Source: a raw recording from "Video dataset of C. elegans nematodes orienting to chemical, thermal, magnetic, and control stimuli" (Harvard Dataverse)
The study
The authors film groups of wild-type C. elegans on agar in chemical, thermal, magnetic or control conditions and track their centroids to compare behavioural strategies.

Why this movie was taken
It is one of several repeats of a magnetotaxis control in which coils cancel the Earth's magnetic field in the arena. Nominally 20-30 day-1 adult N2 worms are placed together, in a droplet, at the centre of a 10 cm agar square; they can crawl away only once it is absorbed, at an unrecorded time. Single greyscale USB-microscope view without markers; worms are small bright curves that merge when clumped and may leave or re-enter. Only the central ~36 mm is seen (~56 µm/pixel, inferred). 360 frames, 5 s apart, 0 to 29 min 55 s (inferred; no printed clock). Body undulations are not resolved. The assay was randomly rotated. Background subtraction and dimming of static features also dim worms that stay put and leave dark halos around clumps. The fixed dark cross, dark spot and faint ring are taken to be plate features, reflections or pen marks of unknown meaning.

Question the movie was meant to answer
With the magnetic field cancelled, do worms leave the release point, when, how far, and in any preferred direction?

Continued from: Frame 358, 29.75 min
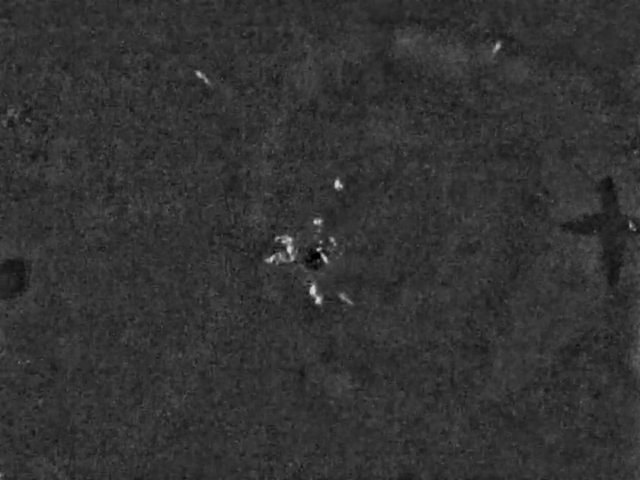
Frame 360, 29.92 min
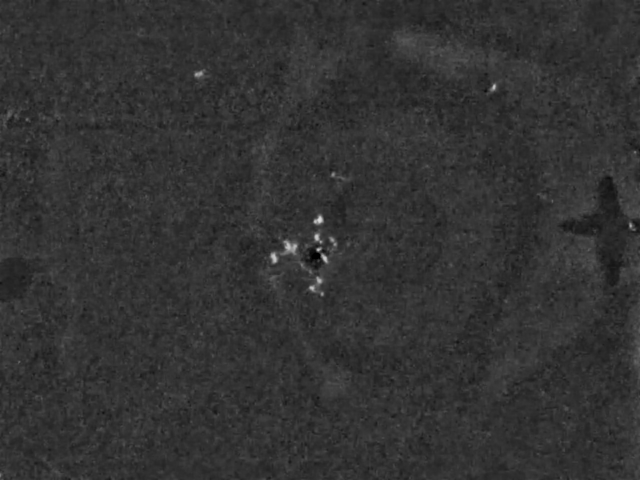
The system ends with partial dispersal: contacts among worms near the release point are still being remade, and the distant animals are not running steadily outward. The flank loop collapses and splits into two bodies or small clusters. A worm about 3 mm out on another side returns at roughly 0.28 mm/s and is no longer separate by 29.92 min, while its neighbours spread apart.

The worm at 4.2 mm moves out about 0.5 mm, then stalls. The one near 12 mm changes posture with little travel, perhaps beginning a turn, and the one near 16 mm comes inward about 2 mm at 0.23 mm/s. Inward travel from there fits wandering as readily as attraction. Several core bodies remain fixed, probably worms that have stopped.

Over 30 minutes, worms do leave with the field cancelled: singly from about 12 min, more of them after 23 min, and the farthest to more than 19 mm. Many turn back and headings at any moment diverge, yet most outward runs that passed 8 mm did so on one side. A single plate, with some worms probably counted more than once, cannot show whether that is a real bias, what caused it, or what the field does.

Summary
*C. elegans* crawls by passing alternating muscle contractions along its body while gripping the agar. Reversals and turns keep a worm searching locally, and suppressing them produces long runs. In this movie, the released worms stayed in one merged, restless clump for about 12 min, sending out bodies that did not stay out; brief detachments appeared by about 6.7 min. A stray worm came in from the edge and joined the clump at about 4.75 min. Residual water or entanglement probably held the group, though droplet absorption was never seen. From 11.9 min single worms left in a trickle, pausing or wavering in places and running at roughly 0.2-0.3 mm/s. From 23.25 min the clump opened into arms and then, by 26.67 min, into separate pieces whose contacts formed and broke within seconds. Some worms ran out of view, while others turned back, circled or rejoined. By 29.92 min most visible worms were still within about 5 mm, a few of them motionless. Dispersal was therefore partial, and worms behaving like runners and like local searchers coexisted.

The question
The movie answers partly. Worms do leave with the field cancelled: 0.00 min shows one clump, 11.92 min the first lasting exit, and 26.09 min a group breaking up. Distances reach more than 19 mm (14.9 and 24.0 min), a lower limit because worms leave view. At 29.92 min most visible worms remain near the release point. Direction is less clear. Paths curve, reverse and diverge, yet nine of eleven outward runs passing 8 mm did so within about 75° of one another, and worms crossed out of view only on the two adjacent sides flanking that sector. This lopsidedness exceeds chance only if every run is a different worm, which is not established. Another no-field plate also spread unevenly, toward a different side of the image. Odour, light, warmth or a few repeat wanderers could cause it. Exit times relative to droplet absorption, and the field's effect, cannot be determined from this plate.

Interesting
Exit was slow at first, then quickened after 23 min as the clump opened. A drying water film or falling entanglement could release worms cooperatively. Moderate confidence in the pattern, low in the cause. Vary droplet volume and humidity, record absorption, and compare worms released singly.

Worms came to the group across open agar: the stray from about 17 mm (2.50-4.75 min), and later one from nearly 11 mm to the flank cluster (29.17-29.67 min). Capillarity cannot reach that far, so local search or chemical cues are candidates; some ascarosides attract hermaphrodites [PMC3254649], though pheromone often repels adults [PMC5543152]. The approaches are fairly secure, attraction is not. Compare tracks with a random-walk model, remove the group, or use pheromone-deficient *daf-22* worms.

Long runs and frequent turning coexisted, as at 28.59 min, when one worm ran to nearly 18 mm while another doubled back near 5-6 mm. The same worm could do both: the one leaving at 16.4 min paused near 8 mm, ran to 17 mm and came back. Changing search state or individual differences could explain this. Moderate confidence, because identities can swap once several worms are free. Track marked worms at higher resolution and align turning rate to each exit.

